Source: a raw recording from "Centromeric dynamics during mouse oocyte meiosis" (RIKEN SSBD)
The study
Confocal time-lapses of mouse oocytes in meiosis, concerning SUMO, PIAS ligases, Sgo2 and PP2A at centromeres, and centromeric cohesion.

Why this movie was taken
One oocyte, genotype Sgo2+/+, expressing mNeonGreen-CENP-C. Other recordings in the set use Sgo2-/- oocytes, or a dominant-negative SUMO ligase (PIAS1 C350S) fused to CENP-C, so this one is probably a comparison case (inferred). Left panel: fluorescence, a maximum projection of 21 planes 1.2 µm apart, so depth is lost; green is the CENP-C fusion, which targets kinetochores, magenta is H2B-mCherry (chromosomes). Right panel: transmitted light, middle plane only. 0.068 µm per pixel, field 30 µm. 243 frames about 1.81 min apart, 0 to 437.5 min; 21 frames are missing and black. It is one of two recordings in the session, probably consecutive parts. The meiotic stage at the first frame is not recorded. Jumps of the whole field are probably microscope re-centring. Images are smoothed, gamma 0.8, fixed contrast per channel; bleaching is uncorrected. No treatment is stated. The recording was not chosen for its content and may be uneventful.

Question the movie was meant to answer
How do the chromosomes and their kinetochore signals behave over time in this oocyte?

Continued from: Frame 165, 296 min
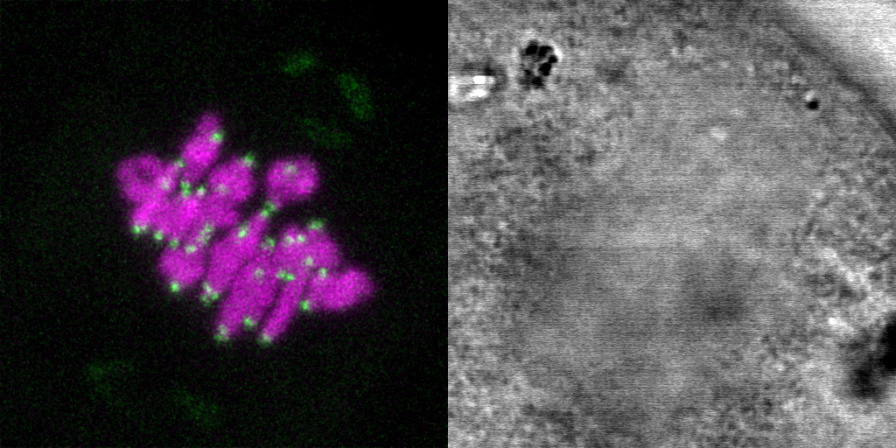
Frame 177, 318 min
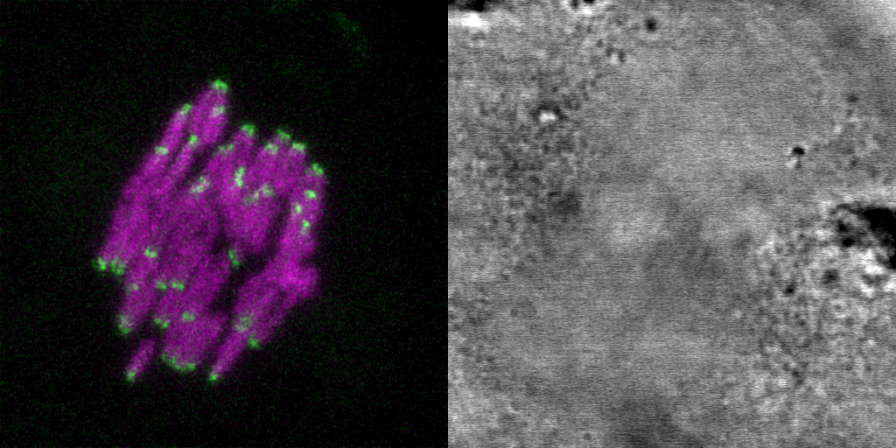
The oocyte has entered anaphase I: its homologues are now being pulled apart toward opposite poles. Through 315 min the bivalents remained compact and rings persisted; by 318 min the chromosomes are drawn into long, near-parallel rods, with CENP-C leading at both outer faces and the leading kinetochores now about 10–14 µm apart. Such an abrupt start after hours of little net change fits switch-like separase activation and cleavage of arm cohesin, though neither is reported here. It also fits my earlier finding of no gradual rise in tension.

Separation is incomplete. A central gap is opening, but arms trail across the midzone, and one edge strand seems continuous between both sides, either still joined or simply overlapping. Several leading CENP-C signals are tight doublets, probably sisters travelling together, as expected with Sgo2-protected centromeric cohesion. The cortex-side polar patches dim and lie about 2 µm farther out, perhaps through spindle elongation; the opposite patches are not visible.

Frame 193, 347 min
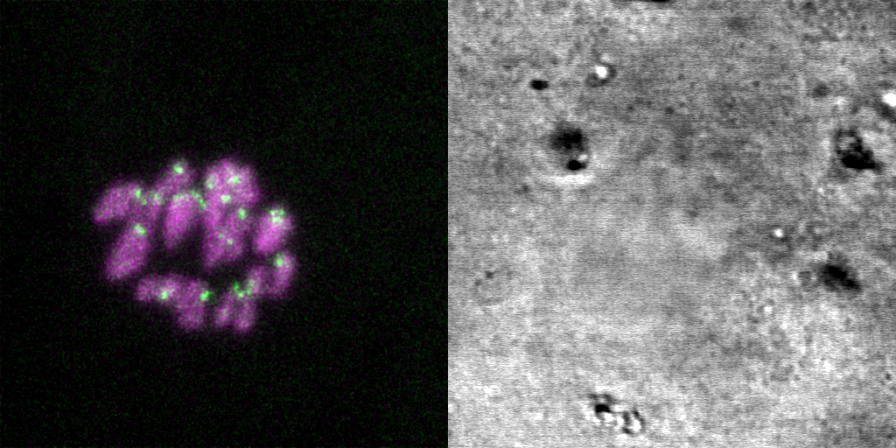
The oocyte completes anaphase I over most of the array: homologues move apart as two sets. A clear gap opens at 324–327 min and widens by 333, so the edge strand I described as possibly still joined was probably trailing arms or overlap. At about 325 min I can pick out roughly 19 CENP-C clusters on each side, which fits one homologue of each bivalent going each way.

Separation is staggered. Two chromosomes, with CENP-C leading toward the departing set, still touch or overlap the other set until about 334 min, through delayed arm release or oblique viewing. They and the departing set then dim while the retained set stays bright, and most of that set has vanished by 338. It therefore leaves the imaged depth as well as the field, and the laggards' fate is unseen. The dim body left at 338–340 traces to the departing set's near edge.

CENP-C doublets at leading ends suggest sisters still travel together, consistent with Sgo2–PP2A protection. The retained chromosomes become stubbier, forming an open ring by 347, through compaction, relaxed pull or tilt. They remain condensed. They were the cortex-facing set at onset, which would suit a polar body, but no furrow is visible, so I cannot tell which cell keeps them.

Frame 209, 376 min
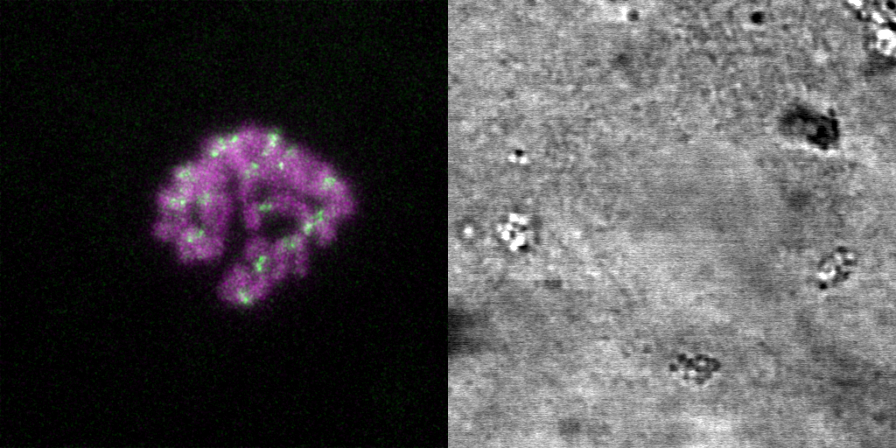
After anaphase I, the retained chromosomes gather side by side into a curved clump, probably as the oocyte passes through telophase I towards meiosis II. Separate, blunt chromosomes merge first along one arc by 353–356 min; by 371–376 most boundaries there are blurred and the ring has opened into a horseshoe. The set still spans about 12–13.5 µm, so the chromosomes seem to associate laterally rather than compact as a group. Tilt or slight chromatin loosening could also blur their edges. H2B-mCherry shows no smooth, rounded nucleus, fitting the usual passage of mouse oocytes to meiosis II without an interphase.

CENP-C doublets remain close together, and no paired signals clearly part, compatible with sister centromeres still joined under Sgo2–PP2A protection. Many lie along the outer arc, but a pole-facing arrangement is no longer obvious.

Granular cytoplasm fills the field without a visible cell edge, which mildly favours this being the egg's set rather than the polar body's; no furrow is seen.

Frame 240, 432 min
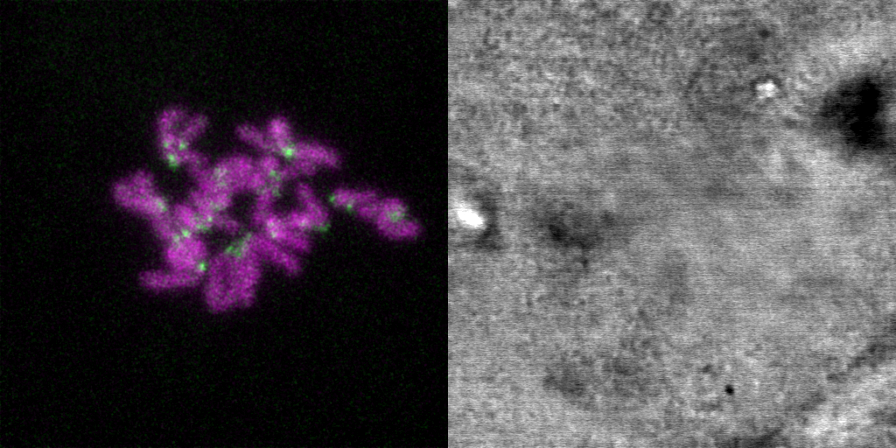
The retained set has probably entered prometaphase II: instead of forming a nucleus, the chromosomes reorganise and scatter while still condensed. The horseshoe persists to about 405 min as arms begin to project. By 414–423 many CENP-C signals lie toward the interior with arms outward, reversing much of the outer-arc arrangement at 376. Between 423 and 432 the set spreads abruptly from about 13–14 to 21 µm, including one outlying body. A forming meiosis II spindle capturing kinetochores while pushing arms outward could drive this, but microtubules are not labelled.

Several chromosomes now appear as Vs with CENP-C at or near the apex, as expected of mouse telocentric sisters with arms released but centromeres joined. This is the clearest support so far for Sgo2-protected cohesion, although overlaps prevent checking every pair. The outlying body carries CENP-C at two places, so it may be two end-to-end chromosomes.

Extensive cytoplasm, and a probable cell edge about 9 µm from the nearest chromosomes at 423 min, strengthen the view that this is the egg's set.

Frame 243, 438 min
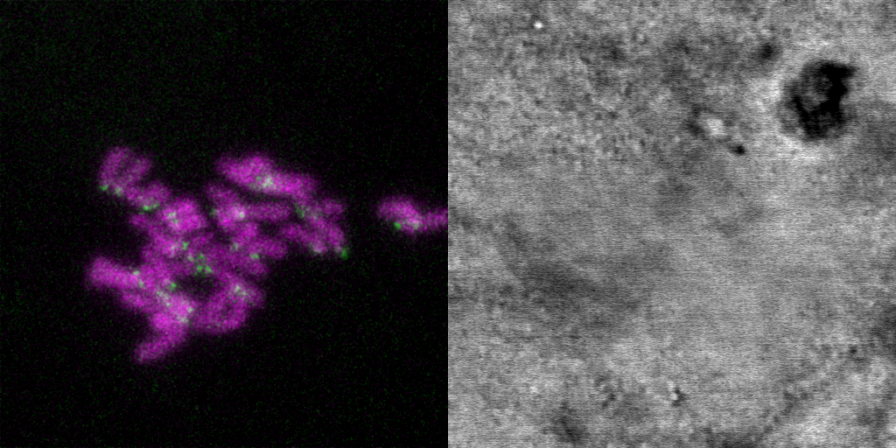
The retained chromosomes, probably the egg's set, keep moving individually in what is probably prometaphase II, with no metaphase II plate by the end of the recording. The outlying body parts in two: by 436 min its inner piece lies with the main group, while the outer one sits across a gap that reaches about 2 µm by 438. Each piece appears to carry CENP-C, supporting two chromosomes end to end rather than one. The outer one has drifted slightly outward, perhaps uncaptured or pulled toward one pole of a forming spindle; microtubules are unlabelled.

The main group loosens from about 15 to 17 µm as chromosomes slide past one another and its central gap narrows. At one edge, a V keeps two close CENP-C spots at its base while its neighbour's signal becomes distinct. No sisters clearly part, so centromeric cohesion evidently persists, as expected with Sgo2.

Thus this oocyte shows prolonged meiosis I, abrupt anaphase I and chromosome rearrangement without decondensation; metaphase II alignment and sister separation remain untested.

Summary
In meiosis I, spindle microtubules pull homologous kinetochores toward opposite poles, while crossovers and arm cohesin hold the bivalents together. From 0 to about 315 min this oocyte kept that balance: CENP-C marked the stretched bivalents' two faces as the array turned and tipped. Near end-on at 246–250 min, about 20 bivalents could be told apart, including closed rings. By 318 min the homologues were being drawn apart, and a clear gap separated the two sets by 324–327 min. This abrupt start fits separase cleaving arm cohesin, although neither was imaged. Two chromosomes lagged until about 334 min; the departing set then dimmed and left the imaged volume, out of depth as well as sideways. The retained, probably egg-side, set gathered into a horseshoe by 371–376 min without forming a rounded nucleus. It spread abruptly at 423–432 min, probably entering prometaphase II. V-shaped chromosomes with CENP-C near the apex suggest sisters still joined at centromeres, as expected with Sgo2–PP2A protection. No metaphase II plate had formed by 438 min.

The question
The movie answers this partly. It clearly shows bivalents persisting under apparent bipolar tension (0–315 min), homologue separation with roughly 19 CENP-C clusters on each side (about 325 min), and chromosomes rearranging while still condensed (347–438 min). Kinetochore pairs are clearest at 240–253 min; spacing changes there mostly reflect spindle tilt, while near-constant spacing in side view (277–296 min) argues against a gradual rise before anaphase. Close CENP-C doublets after anaphase and Vs at 432–438 min support retained sister cohesion, but projection overlap prevents checking every pair. The departed set, the two laggards' fate, polar-body extrusion and sister separation were not seen. One Sgo2+/+ oocyte cannot show what Sgo2, PIAS or SUMO contributes.

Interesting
1. Faint CENP-C patches turn with the spindle on both sides of the plate until anaphase. Similar patches flank the plate in another Sgo2+/+ and an Sgo2-/- oocyte expressing the same fusion, so they are not peculiar to this cell or dependent on Sgo2. They may be excess fusion protein at the several foci of acentriolar poles. I am fairly sure of the polar location but not the identity. Test: co-image pericentrin and tubulin, with mNeonGreen-alone and unlabelled controls.

2. The spindle turns and rocks for hours without a demonstrated approach to the cortex; the plate lies no closer to the visible edge at anaphase onset than at 277 min. This need not be abnormal: spindles perpendicular to the cortex begin anaphase with the midzone about 24 µm away, then migrate further (PMC6168559). Puzzlingly, the retained set was the one facing the visible cortex, yet granular cytoplasm later surrounds it, so rolling or an unseen nearer cortex is possible. Reorientation is clear; its cause and which set became the polar body are not. Test: track both sets, cortex and cytoplasmic landmarks in 3D, with and without actin inhibition.

3. The clustered set spreads from 13–14 to 21 µm within nine minutes (423–432 min), leaving an outlying body that then parts in two. This may mark meiosis II spindle assembly and delayed capture. Spreading is certain, except that tilt could exaggerate it; the mechanism is a guess. Test: image microtubules over a larger field, following the outlier to metaphase II.

